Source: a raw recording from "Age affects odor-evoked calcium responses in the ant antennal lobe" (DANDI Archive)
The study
The authors image odour responses in the antennal lobe of living clonal raider ants (Ooceraea biroi) and ask whether odour coding differs between ants about two weeks old (nurse-like) and about two months old (forager-like). Ants received five general odorants, two alarm pheromones or paraffin oil solvent; odorants were at 3% or 48%.

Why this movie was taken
It is one of many recordings for that comparison and was not chosen for what it shows. A 61-day-old worker (clonal line B; ie1-DsRed, ObirOrco-QF2, 15xQUAS-GCaMP6s) receives 3% ethylpyrazine, a general odorant, triggered from 2.4 to 7.4 s. Two-photon GCaMP6s reports calcium in Orco-positive olfactory sensory axons in glomeruli of the right antennal lobe (up lateral, right anterior; possibly rotated or mirrored). Top: mean of 4 planes 25-70 µm deep; bottom: 4 planes 85-130 µm deep. Left: fluorescence; right: dF/F against the first 3 volumes (dark grey no change, brighter a rise, black a fall). 40 volumes, 1.21 s apart, 0-47.18 s; 0.385 µm pixels. Only 8 of 33 planes are used, so some glomeruli are missed. Planes are aligned in x and y only: depth shifts can cause flicker or mottling, and bleaching slow dimming.

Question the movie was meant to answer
Does calcium in the glomeruli change around the odour presentation, and if so where, when and for how long?

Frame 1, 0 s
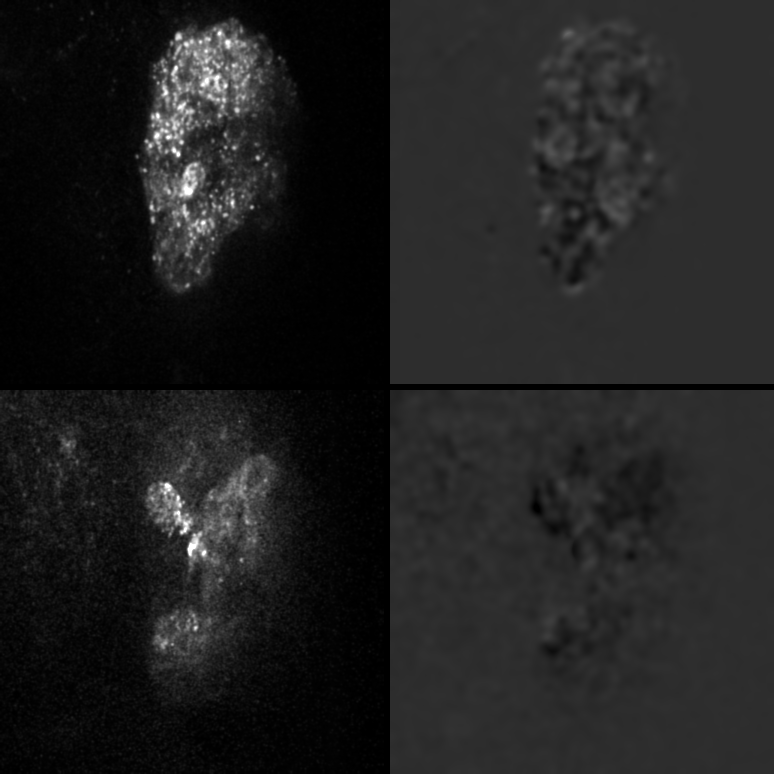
The Orco-positive olfactory sensory neurons send their axons from the antenna into the antennal lobe, where axons expressing the same receptor typically converge on one glomerulus and synapse onto projection neurons and local interneurons. Clonal raider ants have about 500 glomeruli, reflecting their expanded odorant receptor family. When an odorant opens a receptor-Orco channel, the neuron fires and calcium enters its terminals, so GCaMP6s here reports sensory input to the lobe rather than the lobe's output. The ethylpyrazine pulse, still 2.4 s away, will test which of these axon populations respond in an older, forager-like worker.

For now the axons are at rest. Superficially, their terminals fill a densely packed, speckled neuropil, with one small glomerulus standing out; deeper, the signal is concentrated in a few compact glomeruli and fainter neuropil, probably partly because light scatters with depth. This resting brightness reflects GCaMP level and axon density as well as calcium, so a bright glomerulus is not necessarily an active one. The dF/F shows only fine patches of slight rise and fall, with no glomerulus brightening as a unit. Since this volume is part of its own baseline, that mottling probably marks noise and small depth shifts, though weak spontaneous firing cannot be excluded.

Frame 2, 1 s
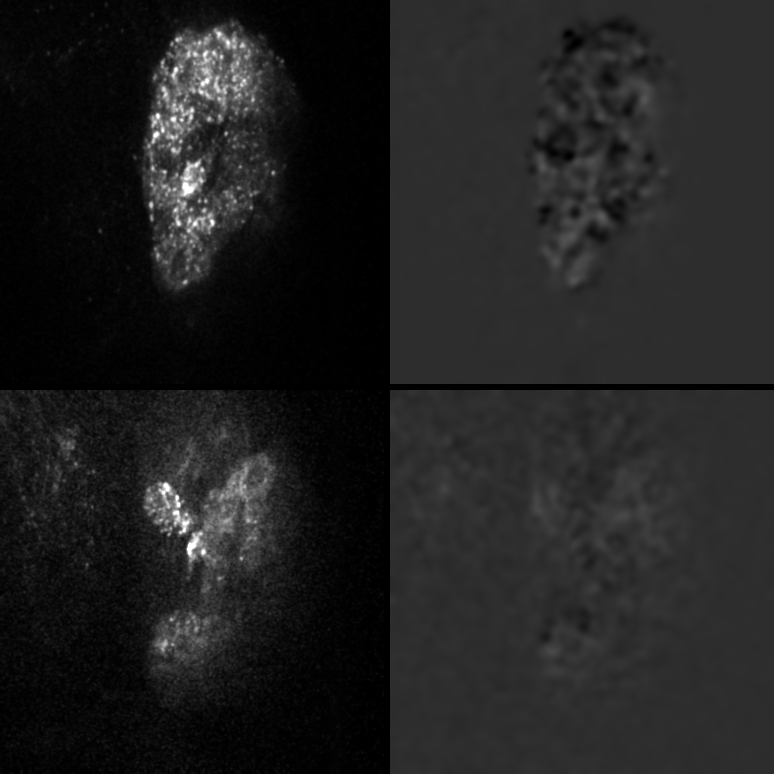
The sensory axons are still at rest, with the odour pulse more than a second away, and no glomerulus has switched on as a unit. In the superficial neuropil, the small patches of rise and fall have rearranged and several have swapped sign: the narrow, probably medial, end of the lobe went from mostly below baseline to slightly above it. The compact deep glomeruli, slightly low at first, have come back to about baseline.

Such reversals are expected when each volume is compared with an average that includes it. The deep neuropil also shows its faint streaks and outlines a little more clearly, which fits a small shift in depth better than calcium entry into one receptor's axons. This supports the earlier reading of the mottling as mainly noise and movement, though weak spontaneous firing remains possible. It also sets the bar: an odour response should fill a glomerulus coherently and persist across several volumes.

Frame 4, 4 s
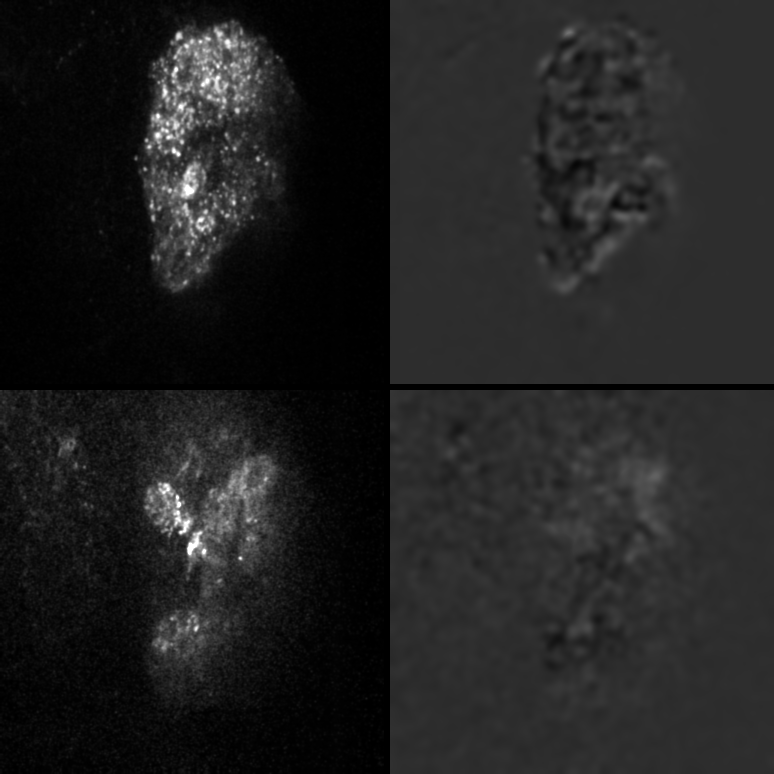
The odour pulse began about 1.2 s ago, but the sensory axons show no clear glomerular response yet. The lobe has again shifted a little, by no more than it did before the odour: the superficial terminals rearranged most between 0 and 1 s. A thin rise now lines the narrow, probably medial, end of the superficial neuropil and the adjoining, probably anterior, margin, while much of the interior falls. A rim beside a darker core suggests that a slightly different cross-section has come into view. Near the narrow end, a small ring-shaped glomerulus has become distinct without a matching solid rise in dF/F, which also fits a shift.

Deeper, the dim neuropil on the probably anterolateral side rises weakly and diffusely, by about 15%, while the compact glomeruli stay near baseline. Early calcium entry there cannot be excluded; odour takes time to reach the antenna, and GCaMP6s rises slowly. The test is whether any rise fills a glomerulus and persists.

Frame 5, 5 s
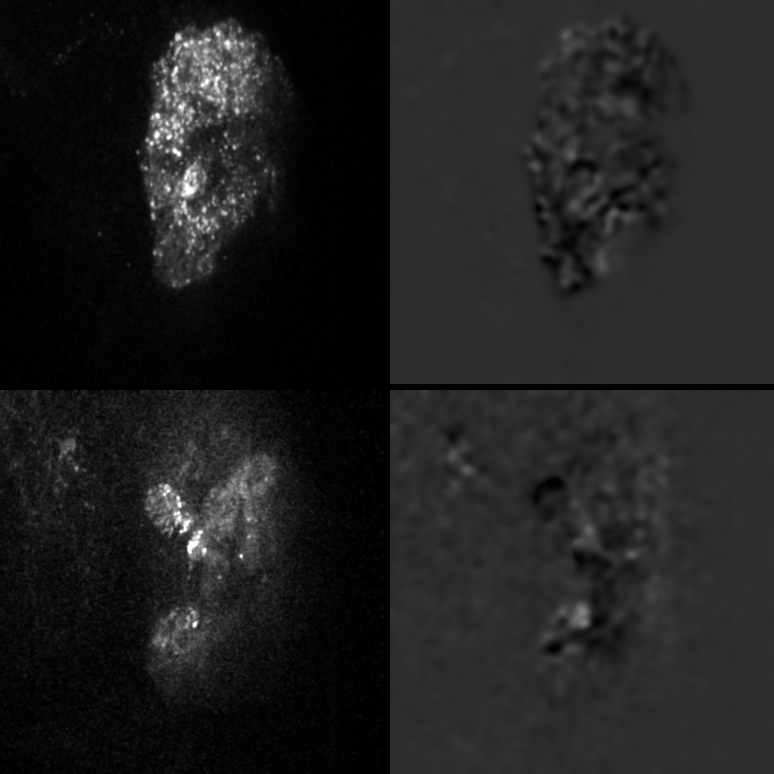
The odour has now been on for about 2.4 s, yet no population of sensory axons shows a clear, glomerulus-wide calcium rise; what this interval shows most plainly is the lobe moving. In the superficial neuropil, the rise along the medial and anterior margin has mostly given way to mixed rise and fall, and the small ring-shaped glomerulus has dropped out of view, supporting the earlier reading of a depth shift. The diffuse anterolateral rise in the deep neuropil has also largely faded, so it fails the persistence test as an early response.

The compact deep glomeruli now change unevenly. The more posterior one loses signal along its lateral edge, while the medial one pairs a lateral rise with a medial fall. Such split patterns probably mean the tissue tilted or changed depth, since a simple sideways slide would shift both edges alike. The medial glomerulus's partial rise could still hide some calcium entry; it would need to spread and last.

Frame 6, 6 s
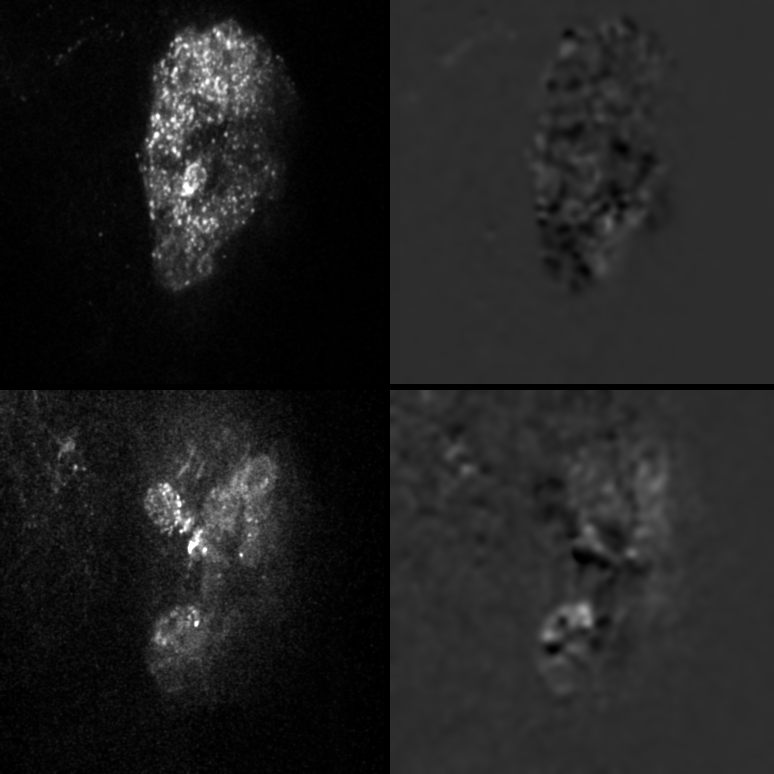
The odour has been on for about 3.6 s, and the medial deep glomerulus is now the best candidate for a response, though movement still explains much of what has changed. Its rise has lasted a second volume and spread from the lateral part along the posterior edge, as calcium entering one receptor's axons might. It does not fill the glomerulus, however: sharp dark gaps remain inside and along its medial side, and a faint rounded outline, probably a neighbouring glomerulus, has emerged just medial to it.

The deep anterolateral neuropil has risen weakly again, after fading at 5 s. A ring-shaped glomerulus and short streaks, probably axon bundles, have also become clearer nearby, so a new depth coming into view is the simpler explanation, with weak calcium entry possible. The posterior glomerulus has recovered most of its lateral loss without rising above baseline. The superficial axons show only mottled change, with falls prominent medially, and no coherent glomerular response.

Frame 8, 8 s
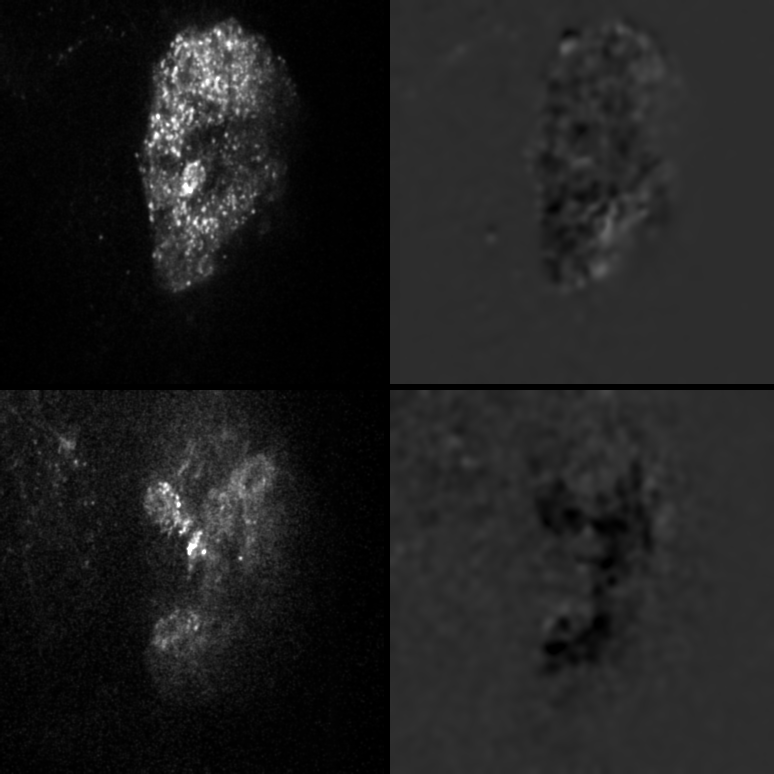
A first candidate for an odour-driven response appears at the anterior margin, about 1 s after the pulse ended and 6 s after it was triggered. Just medial to the larger ring-shaped deep glomerulus, a faint patch stays about 16% above baseline while its surroundings drop, so its contrast has grown by about a quarter. It is too weak to judge from one volume, but a response to odour that took a few seconds to reach the antenna could begin this way.

The medial deep glomerulus loses its standing. Its partial rise was already weakening at 7 s, with the odour still on, and most of it has now fallen below baseline. That fall belongs to a chain running from the posterior glomerulus, through the neuropil between them and along the anterior side. Because it crosses glomerular boundaries within one volume, a depth shift fits better than calcium clearing from one receptor's axons. The posterior glomerulus did dim as a rounded unit at 7 s, so reduced firing or inhibition is possible, but its dip now merges with the wider fall.

Superficially, a weak rise has returned along the anteromedial margin, again suggesting movement.

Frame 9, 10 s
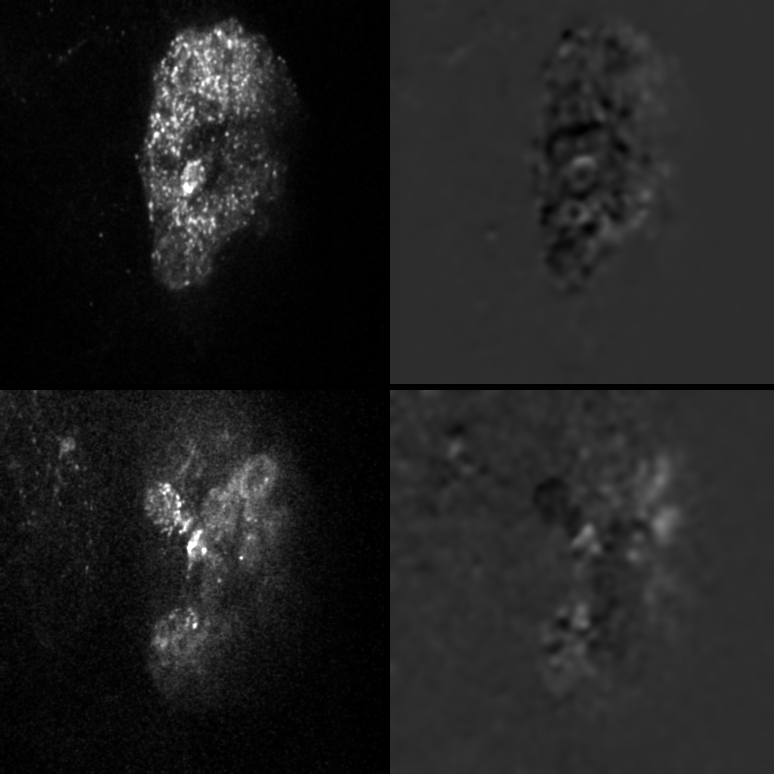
One population of sensory axons has probably switched on, about 2.3 s after the odour pulse ended. A small spot at the anterior margin, just medial to the ring-shaped glomerulus, now stands about 75% above baseline, with a rounded profile roughly 10 µm across that was not distinct before the odour. In another recording of this ant given 3% ethylpyrazine, the corresponding place also rose at about 8-10 s; it did not rise with isopropanol. That match makes an ethylpyrazine response more likely than a chance depth shift. The delay probably reflects, at least partly, the odour's travel to the antenna. Movement contributes: the ring's outline sharpened, and a streak along it rose too.

The broad chain of falls in the deep lobe has broken up within one volume, which supports a passing movement, and the medial glomerulus has returned to a patchwork of rise and fall. The posterior glomerulus remains a weak, rounded dip while the bright terminals just anteromedial to it rise, so reduced firing or presynaptic inhibition is possible, though a local depth change could do the same.

Superficially, a dark band and a thin ring of rise around the small glomerulus look like displaced edges, not activation.

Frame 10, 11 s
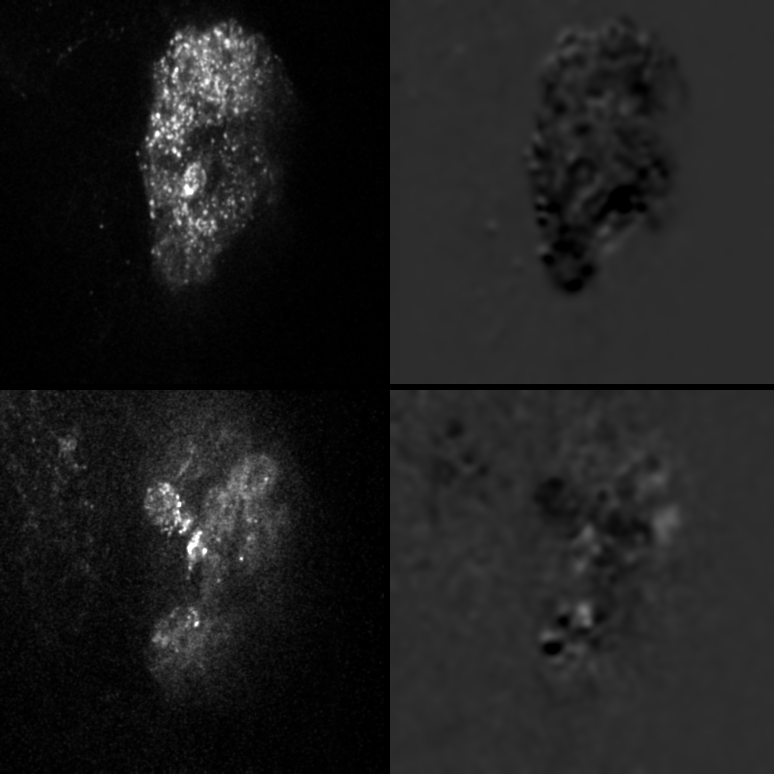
The sensory axons in the small anterior spot keep their raised calcium about 3.5 s after the odour ended. The spot has dimmed from about 75% to 50% above baseline, but no more than the tissue around it, while the streak along the blurring ring-shaped glomerulus has faded. The rise in the spot therefore does not depend on the depth that sharpened the ring, which supports a response to ethylpyrazine.

The superficial axons show a broad, abrupt loss of signal that probably comes from movement. The anteromedial neuropil, where a weak rise ran at 10 s, now holds a deep, irregular fall with only a thin rise along its outer edge, and the narrow medial tip has also darkened in separate patches. A reversal within one volume, crossing several glomeruli, fits a tilt or depth shift better than a drop in firing by one receptor's axons.

The posterior glomerulus keeps its rounded dip, making reduced firing or presynaptic inhibition worth following, though lasting displacement could explain it. The medial glomerulus shows only paired spots of rise and fall, without coherent activation.

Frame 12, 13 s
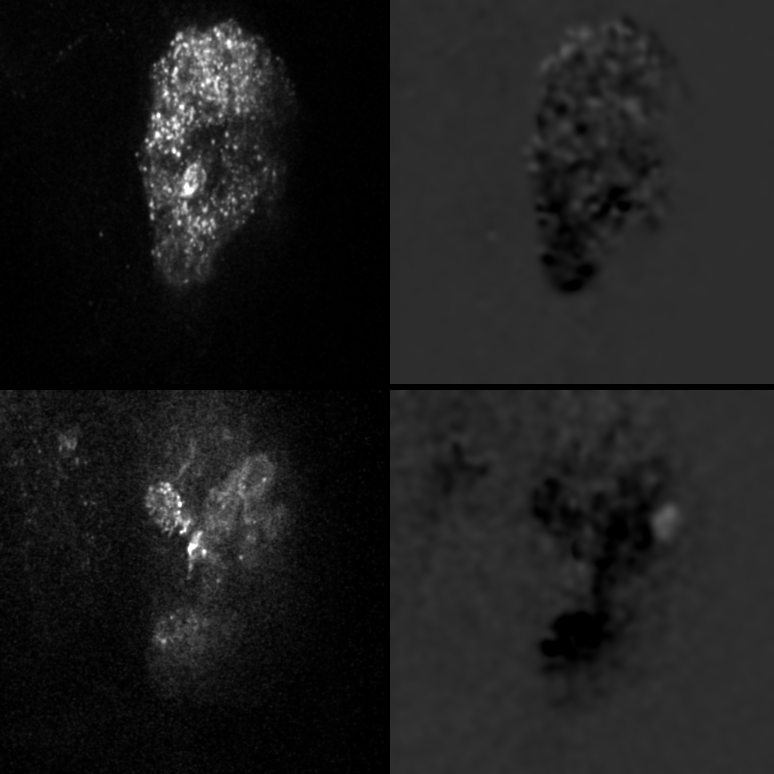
The sensory axons in the small anterior spot hold their calcium rise about 6 s after the odour ended, even as the neuropil around them falls. The spot remains about 50% above baseline and now stands out from its surroundings more clearly than at 11 s. A compact rise that survives an opposite change in its neighbours is hard to explain by movement alone, so it remains the likeliest response to ethylpyrazine, now outlasting the pulse.

The medial deep glomerulus lost signal abruptly, most likely because the lobe moved in depth again. It was still patchy at 12 s, then fell almost as a whole within one volume, and the bright terminals along its anterior edge dropped out of view. The fall joins a chain running up the anterior neuropil, much like the one at 8 s, so a recurring displacement fits better than several receptor populations falling silent together. The superficial axons agree: the lateral neuropil recovered slightly while the medial tip stayed low, as a tilt would produce.

The posterior glomerulus's dip is now irregular and part of the wider loss, weakening the case for inhibition.

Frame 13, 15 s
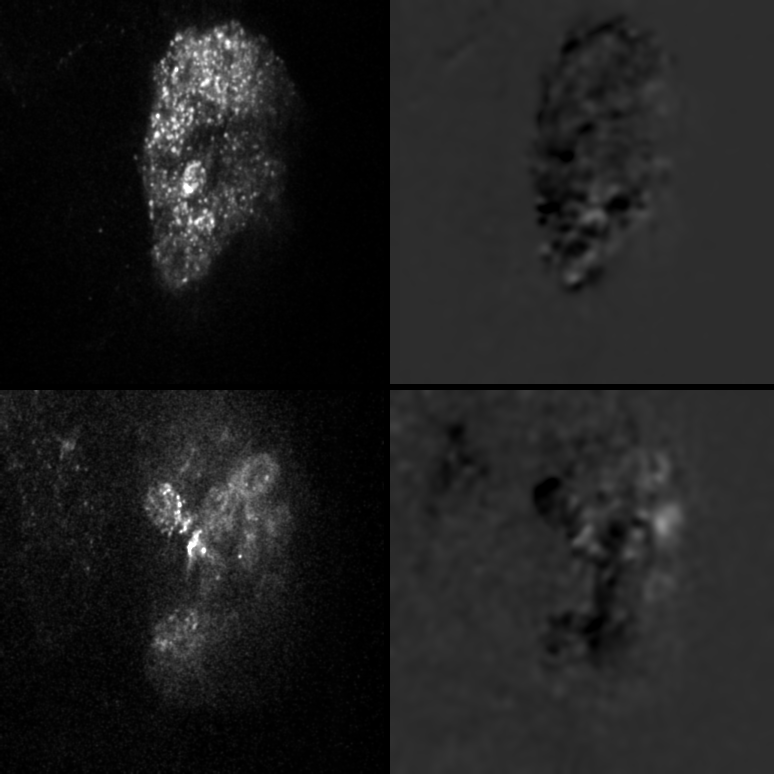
The sensory axons in the small anterior spot are about twice as bright as at baseline, some 7 s after the odour ended. The spot kept its rise through the broad fall at 13 s and brightened when that fall partly reversed. Its contrast with its surroundings changed little, so the latest brightening mostly reflects the tissue returning, while the lasting rise beneath it probably reports calcium held up in one receptor's axons. The ring-shaped glomerulus just lateral to it has sharpened with only a faint rise, and another weak rise has appeared medially, so depth adds a little. In fly sensory axons, a 5 s odour also recruits a slightly delayed calcium component from internal stores (PMC3226658), so calcium need not follow the pulse exactly.

The medial glomerulus went from a nearly solid fall to a patchwork within one volume, while the superficial medial tip changed from a fall to a mixture with some rise. Both recoveries support a lobe shift at 13 s. The posterior glomerulus's fall now occupies mainly its posterolateral part, favouring displacement over inhibition of one receptor's axons.

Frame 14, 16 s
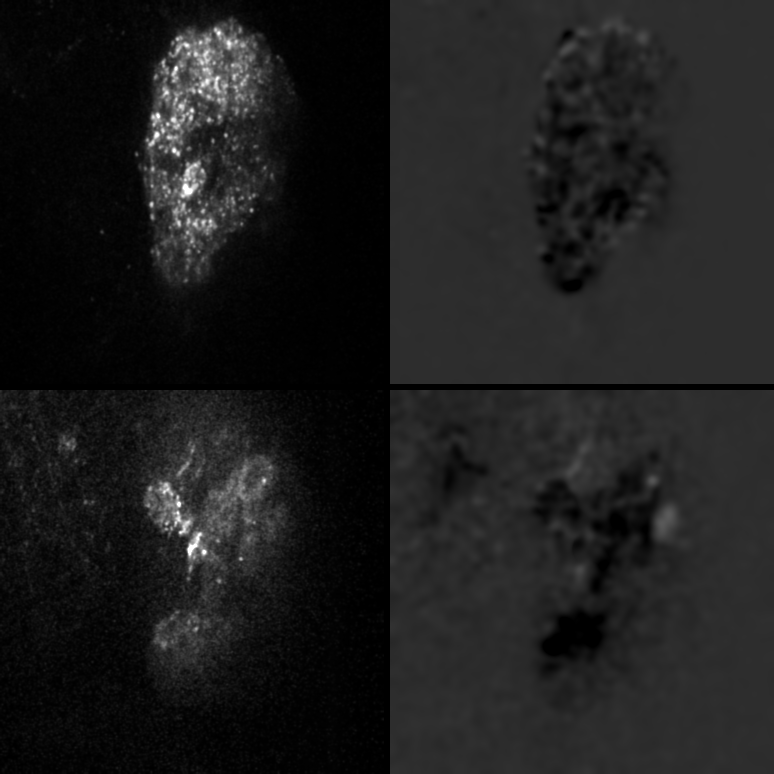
The lobe has probably shifted in depth again, about 9 s after the odour ended. The medial deep glomerulus went from patchy to an almost solid fall within one volume, repeating its drop at 13 s, while losses spread through the anterior neuropil. A thin process, probably an axon bundle, came into view beside the posterior glomerulus with a matching streak of rise, as a new depth would produce. Superficially, the medial tip darkened again while a faint rise outlined the lateral margin, suggesting tilt.

The small anterior spot dropped from nearly twice baseline to about 50% above it, but the tissue around it fell in proportion, so its contrast is unchanged. The faint rises in the ring-shaped glomerulus and medial to the spot disappeared, so those were probably depth effects. The spot has now outlasted two such shifts, which favours a lasting calcium rise in one receptor's axons, probably evoked by ethylpyrazine. The posterior glomerulus's fall has become shallower and patchy, further weakening the case for inhibition.

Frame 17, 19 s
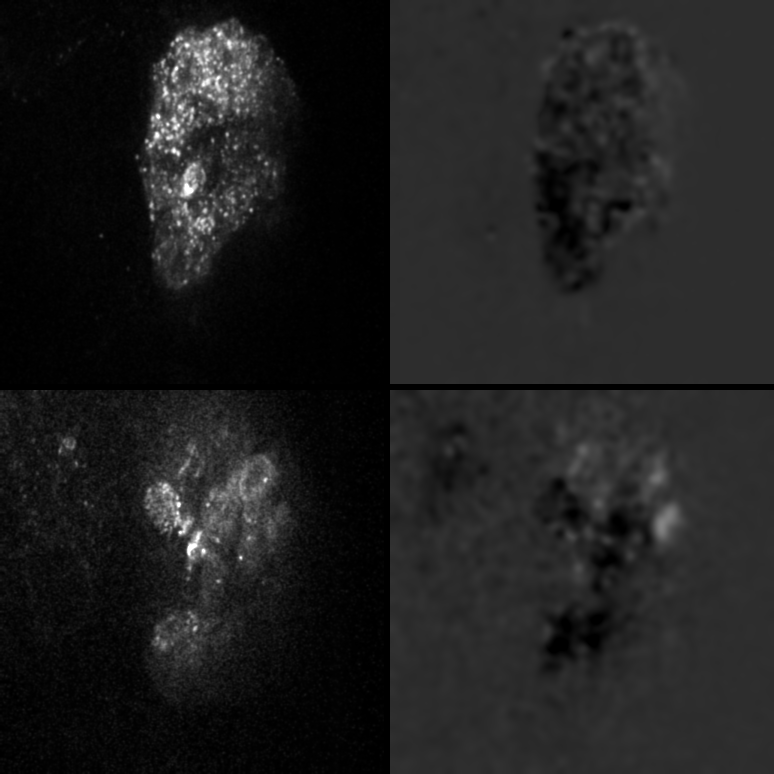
The sensory axons in the small anterior spot hold a strong signal, now about 12 s after the odour ended. The rise grew at 17 s, reached about twice baseline at 18 s and has held, still as a smooth, slightly elongated oval, while the tissue around it kept changing. Its contrast with its surroundings also peaked at 17-18 s, so this growth is more than tissue returning to view. The ring-shaped glomerulus beside it has sharpened and risen along its anterior edge, so depth may still contribute. The response probably outlasts the pulse because odour lingers at the antenna or the axons keep firing; GCaMP6s alone decays too fast to explain it.

The posterior glomerulus dipped as a rounded unit, deepest at 18 s, then became shallow and patchy within one volume. The nearby axon bundle faded during the dip and returned afterwards, favouring a depth shift over inhibition. The medial glomerulus remains low but less solidly so, and a broad fall through the superficial posteromedial neuropil again suggests tilt.

